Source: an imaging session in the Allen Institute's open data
# Inhibitory neurons of visual cortex in a mouse that quit its task and came back

For eleven minutes this mouse worked for water by reporting changes in a stream of pictures. Then she stopped. For 43 minutes she ran in bouts on her wheel and let 247 changes in a row go by. With five minutes left, she went back to work. The pictures kept coming throughout and she ran during most of all three periods, so her return helps separate the effect of doing a task from the effects of movement and passing time.

About 500 inhibitory neurons in her primary visual cortex were recorded all the while. They kept signalling the changes she ignored, but their response was about 40% larger when she worked, both before and after the break, or 25 to 30% allowing for her altered gait. Among them was a group of about 30 cells that surged slowly together. These cells were quiet while she ran through the break, yet became active in its long pauses, during work and during a film.

## The circuit and the experiment

Cortical inhibition comes from several families of interneurons. From other work, parvalbumin (PV) cells inhibit the cell bodies of excitatory neurons, and somatostatin (SST) cells inhibit their dendrites. VIP cells mainly inhibit other interneurons. Layer 1, at the surface, has its own inhibitory cells, which sit among axons arriving from distant parts of the brain.

In this adult female, the calcium indicator jGCaMP8s was targeted to all inhibitory families at once. Eight planes, from 22 to 312 µm deep, were imaged about 11 times a second and yielded 503 cells. The families cannot be told apart here, so any family name attached to a group below is a guess. Activity is given as ΔF/F, the percentage by which a cell's fluorescence exceeds its baseline. A response is the rise from just before an image.

One of eight natural images from the training set appeared for 250 ms every 750 ms. The image repeated several times and then changed, and after five free rewards only a prompt lick earned water. On 184 occasions a repeat was left out. Five minutes of grey screen came before and after the hour-long task, and a 30-second film, shown ten times, ended the session. No pupil or eye measurements were available, so arousal can be judged only from running and licking.

## The first 200 milliseconds are stronger during work

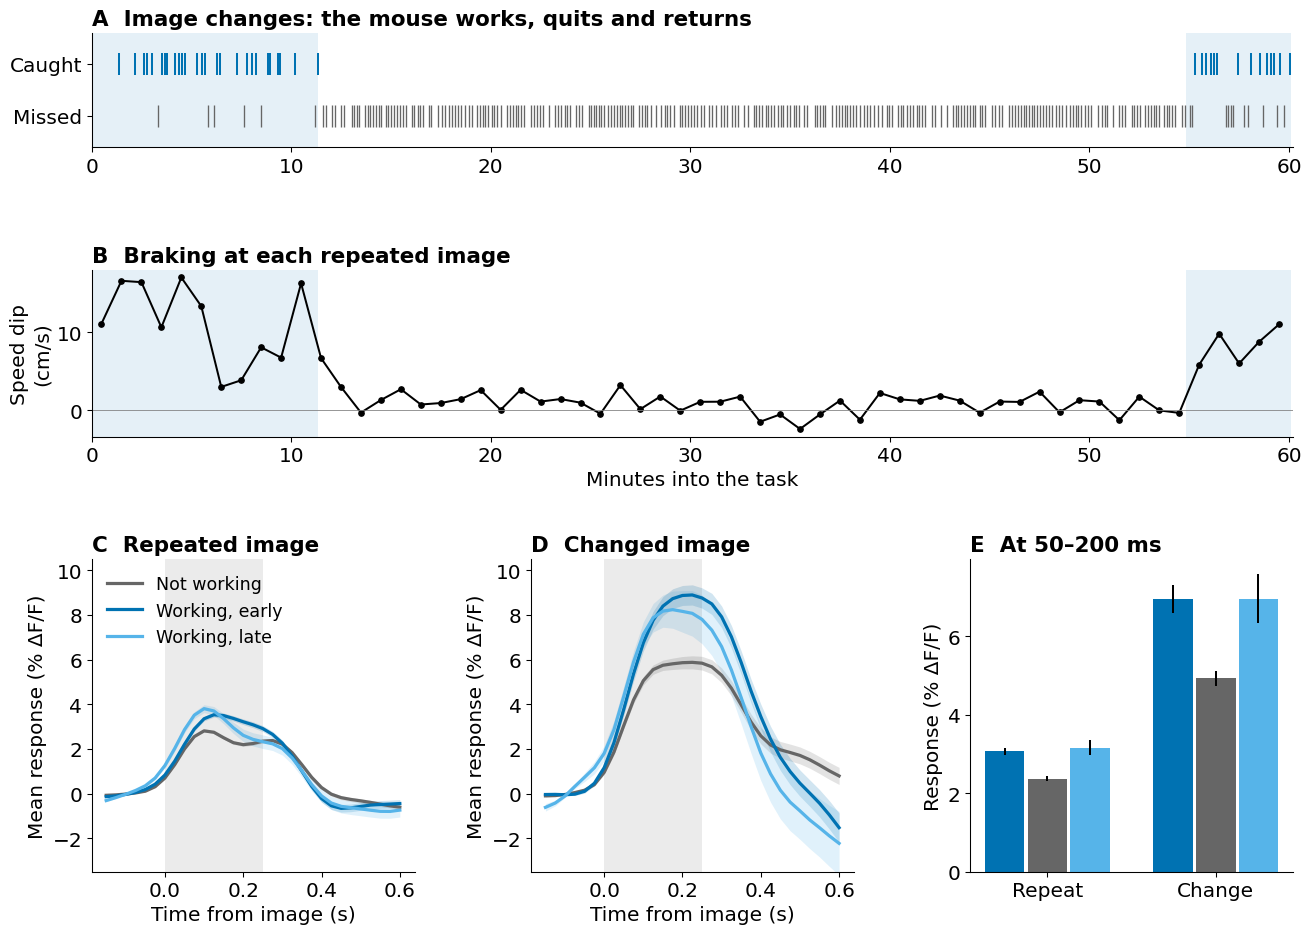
The mouse caught 27 of 33 changes in the first period, none of 247 in the break and 14 of 25 after returning (panel A). Her legs told the same story. While working she braked at repeated images even when she did not lick, losing 11 cm/s in the first period and 8 cm/s in the last (panel B). In the break the dip shrank to 1 cm/s, although she ran faster on average. She barely slowed when an image was omitted, so the picture itself set off the braking.

The interneurons followed this switch in both directions (panels C to E). With the mouse running, their mean response 50 to 200 ms after a changed image was 7.0% in the first period, 4.9% in the break and 7.0% again after her return. Responses to repeated images went from 3.1% to 2.4% and back to 3.2%.

The difference for changes held when running speed and image were matched, and when the old image had been repeated a similar number of times. Allowing for her stop-and-go gait over the preceding second and a half reduced it to 25 to 30%. No clear boost appeared when the image was omitted. Fading of the indicator does not fit, because the response stayed level through the break (5.0%, 4.7% and 5.0% in successive thirds) and then recovered. The surrounding mesh of inhibitory fibres shared the boost, mainly in the first period, but the cell bodies kept theirs when that background was fully subtracted.

There were only two switches of state, which limits certainty: sliding the working periods along the session gave an effect as large 3% of the time. Firing rates inferred from the calcium signal showed the boost less consistently. The boost for repeats was also fragile, and came and went when measured slightly later with speed matched throughout the image.

Because the boost comes early and affects both superficial and deep cells, one possible cause is a standing increase in the circuit's responsiveness, set before the image arrives. Acetylcholine or feedback from higher areas could supply it, although a wider pupil or a shift of gaze could also strengthen the input. Interneurons pool local excitation, so they may simply be reporting a stronger response in their excitatory neighbours.

## The circuit detects the changes that the mouse ignores

During the break, 320 of the 503 cells (64%) responded more to an image when it was new than when the same image was a repeat. Only four responded less. The preference was as common in the plane nearest the surface as in the whole population.

The pattern across cells identified single changes well. On a scale where 0.5 is chance and 1 is perfect, it separated changes from repeats with a score of 0.90 on held-out trials, against 0.47 to 0.55 for shuffled ones. The score was about as high when the mouse stood still. The same pattern scored 0.97 while she worked. The signal was brief, and had largely gone by the second showing of the new image.

The 247 misses therefore did not arise because visual cortex lost the change. Some of the information even reached her legs: she slowed by about 2 cm/s more at ignored changes than at repeats. What lapsed was probably the link from seeing to licking, somewhere downstream.

The likely source of the signal is adaptation. Inputs carrying the repeated image weaken, and a new image arrives through fresh ones. Models built on depressing synapses reproduce both neural responses and errors in this task (Hu and colleagues, 2021). Such a mechanism would run whether or not the animal cares.

## A slow ensemble is active in long pauses, work and a film

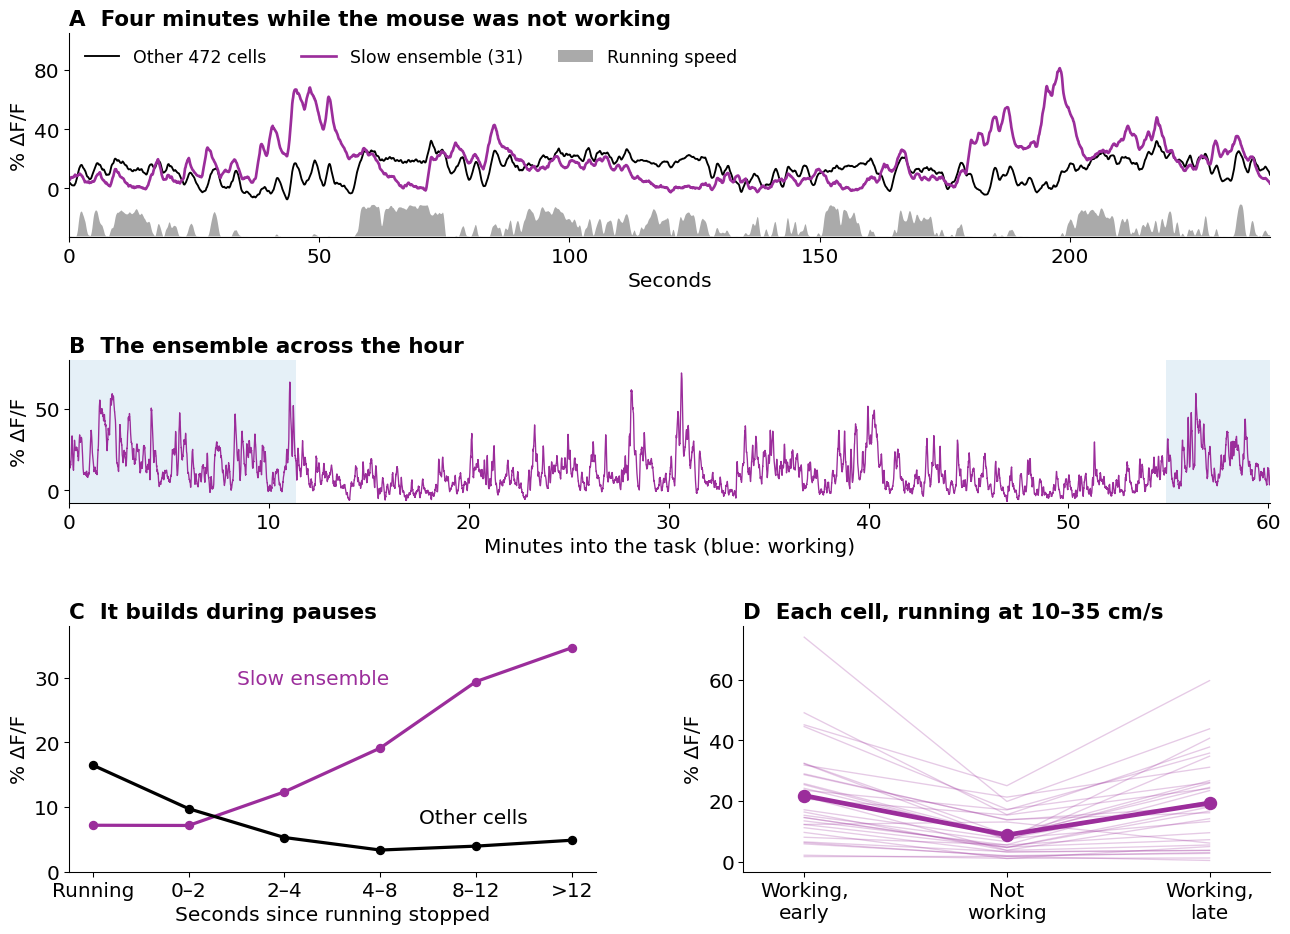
Thirty-one cells, 6% of the population, rose and fell together over many seconds, largely apart from everyone else (panel A shows the two largest surges of the break). They produced 32 large surges at irregular intervals in the 70 minutes before the film, each typically lasting 10 seconds. Repeated images moved them by only about 1% and changes by 3.5%, whereas the surges exceeded 30%.

Twenty-five of these cells lay between 88 and 156 µm, roughly the top of layer 2/3. Two were nearer the surface and four were in the deepest plane. They were scattered among other interneurons, a median of 170 µm from one another. The group was picked out from activity during the break alone, yet it held together at all other times. Its members' correlation with each other was about 0.5 during grey screen, work and the film. Their correlation with other interneurons was 0.12 to 0.22.

During the break the ensemble behaved like a signal of rest (panel C). Its activity averaged 7% during running, 19% at 4 to 8 seconds into a pause, and 29% at 8 to 12 seconds. Over the same interval the other cells fell from about 16% to 4%. Long pauses were few, and the build-up appeared in 9 of the 12 longest. It was inconsistent on the grey screen and absent during the film.

A rest signal should have been low while the mouse worked, since she then never paused for long. Instead it doubled (panels B and D). At similar running speeds the ensemble averaged 22% in the first working period, 9% in the break and 19% after her return, with the grey screen in between at 15%. Other cells also rose after her return, from 15% to 22%, but showed no fall when she quit. Twenty-nine of the 31 cells were more active in both working periods than in the break, compared with 31% of other cells. Her stop-and-go gait did not account for this. The ensemble's relation to recent running, learned from the break, predicted no rise during work.

Nor is the ensemble simply a signal of working. Its level just before a change did not distinguish catches from misses. It was most active of all during the film, at 32%, and there it followed the scenes. It swung between about 14% and 58% at the same points in the clip, with a correlation of 0.9 between the averages of odd and even showings, even allowing for running. Cells that barely respond to a flashed picture can thus be strongly driven by a moving one.

Movement of the brain is an unlikely explanation, because large surges occurred with the wheel almost still and were shared across planes. The signal was about twelve times larger in the cell bodies than in the tissue around them. The focus drifted by up to 7 µm over the session, but a steady drift would not produce both a fall and a recovery. The group's border is not sharp, however, and up to five members could be cells seen twice.

One guess is that these cells combine visual drive with a slow, shared neuromodulatory input, which would explain why they also surge in front of a blank screen. Unmeasured changes of pupil or gaze could contribute too. Interneuron subtypes are known to differ in their dependence on state. One superficial VIP type is more active at rest than in running, as are some PV and SST types (Bugeon and colleagues, 2022). Depth makes the VIP type a candidate, but nothing here identifies the cells.

## False alarms are not preceded by a change-sized response

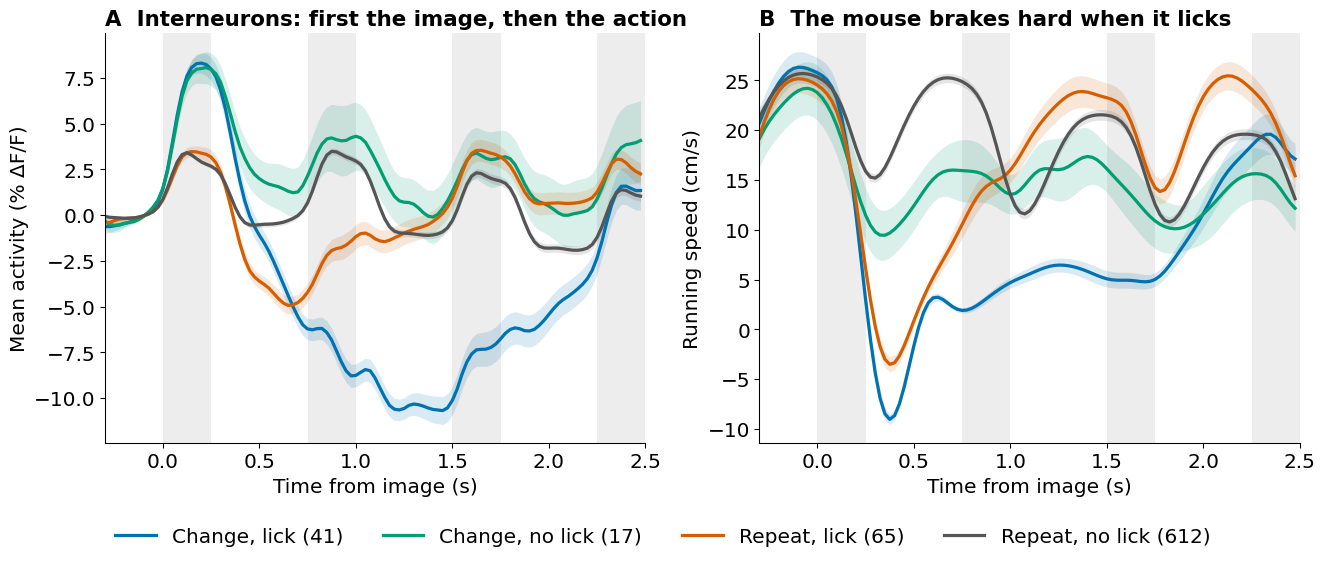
If the mouse licked by mistake because her cortex had mistaken a repeat for a change, those repeats should evoke a change-sized response. They did not. While she worked, the early response was 3.0% for 65 repeats that drew a lick and 2.9% for 612 that did not. Changes evoked 6.8% when caught and 6.5% when missed. With only 17 misses, a modest advantage for caught changes remains possible, and one was hinted at once image and speed were allowed for.

This comparison also shows that braking does not create the change response. She braked almost as hard for false alarms as for catches, yet the early response stayed at the level of a repeat.

The detailed pattern across cells did carry some warning of a false alarm. On the same 0.5-to-1 scale, it scored 0.54 before the image, within the range of chance. It reached 0.63 at 50 to 200 ms, just beyond chance, and 0.77 at 200 to 350 ms. The lick came at a median of 410 ms. But by 200 to 350 ms the wheel alone predicted the lick equally well, at 0.78.

These interneurons thus report the picture first and the action afterwards. False alarms may begin in cells not recorded here, perhaps as guesses based on elapsed time, and reach these interneurons along with the movement.

## Inhibitory activity collapses while the mouse drinks

Running was a powerful influence on these cells. During the break, 386 cells (77%) increased their activity with speed. Only about one in ten decreased it, including more than half of the slow ensemble. The effect was closer to a switch than a speedometer. Mean activity was 5% at rest, already 11% at a shuffle of 1 to 5 cm/s, and 16% at any speed above 20 cm/s. Yet the population kept track of the picture in either state: its pattern of activity identified which of the eight was being repeated on about 98% of still trials and virtually all running ones. Running is known to excite VIP, SST and PV cells alike during visual stimulation (Pakan and colleagues, 2016).

When the mouse caught a change and stopped to drink, this drive fell away (blue trace in the figure above, drawn relative to the level before the image). About a second after the change, 443 cells (88%) were less active than before it, and only eight were more active. Mean activity fell from 17% to 6% and recovered by about 2.4 seconds. Reward excited almost none of these interneurons on this time scale.

Stopping explains much of the collapse. Comparable halts during the break, with no licking or water, lowered activity by 7 percentage points, against 11 after a catch. The remainder could reflect drinking, reward or the higher starting level during work. The probable mechanism is withdrawal of movement-related input. Excitatory cells may lose that input too, so the drop need not mean that they are released from inhibition.

## Superficial cells climb whenever the screen stays blank

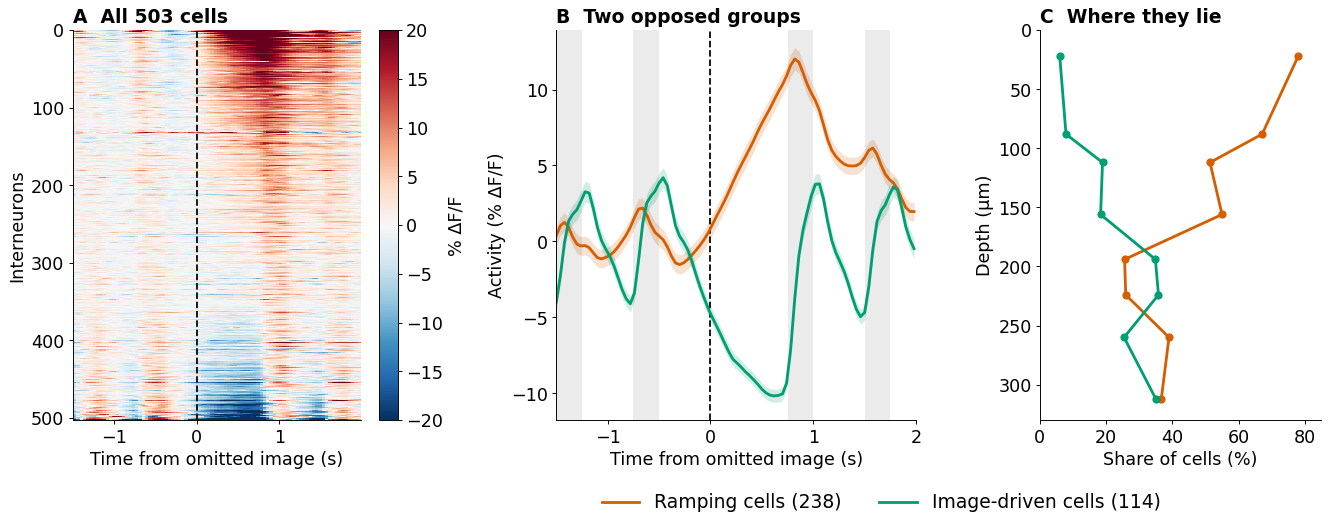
Omitted images split the population. In the lengthened gap, 238 cells (47%) climbed, by 10 percentage points on average. Another 114 (23%), which were driven by each image, sank when it failed to come. Each cell's average response was nearly identical in odd and even omissions (correlation 0.96).

The two groups were arranged by depth. Ramping cells made up 78% of the plane nearest the surface, presumably layer 1, and 67% at 88 µm, but only 26% at around 200 µm and just under 40% in the two deepest planes. Image-driven cells rose from 6 to 8% in the top two planes to between 25% and 36% in the deepest four. Ramping cells therefore dominate near the surface, while the two kinds are mixed deeper down.

The ramp does not look like surprise. It began about 300 ms before the image was due, as it did in every ordinary gap. It steepened somewhat and continued until the next picture cut it off. Nor did it need the task. It measured 9 points in the first working period and 10 in the break, and was much the same when the wheel was motionless. It was larger, at 15 points, after her return, but that rests on 13 omissions. When the images ended for good, 84% of ramping cells were more active over the next minute than over the previous one, against about 40% of image-driven cells.

VIP cells are known to ramp between familiar images and through omissions (Garrett and colleagues, 2020). Electrical recordings likewise show firing that climbs straight through the moment of omission (Nitzan and Buzsáki, 2025). The abundance of ramping cells so near the surface, where VIP cells are a minority, suggests that other layer 1 interneurons share the behaviour. The simplest mechanism would be release from inhibition. Each picture recruits image-driven cells, plausibly SST and PV cells, which could hold the superficial cells down until their effect wears off.

## A gap makes the old picture look partly new

The working mouse almost never licked at an omission itself, doing so on 2 of 41 occasions. But she licked at 17 of 44 pictures that followed one (39%), against 10% of ordinary repeats, although the picture had not changed. Other mice make the same error (Hu and colleagues, 2021).

The interneurons show a possible reason. Take a scale on which the population's response to a repeat is 0 and its response to a true change is 1. The picture after a gap scored about 0.4. This was measured during the break, so preparing to lick cannot explain it. The figure is rough: other ways of measuring it, some allowing for the slow decay of calcium signals, mostly gave between a quarter and two thirds. The likeness was also loose. Across cells, the extra response after a gap correlated only about 0.35 with the extra response to a change.

Lengthening the blank from 0.5 to 1.25 seconds thus restores part of the response that repetition removes, as recovery from adaptation predicts. Whether this drives the mistaken licks remains open. After a gap, the pictures she licked at evoked no more change-like a response than those she let pass.

## What the session adds

In this one mouse, the basic operations of the inhibitory circuit did not depend on the task. Cells marked changes, ramped through blanks and followed running whether or not she used the pictures. Two things accompanied work, and both came back when she did: a larger early visual response across the population, and a doubling of activity in a small, slow, mostly superficial ensemble that a film also drives. Whether either helps to cause engagement, or merely follows it, cannot be settled by watching. The identity of those 30 or so cells, and their relation to pupil size and gaze, are the most useful things to learn next.

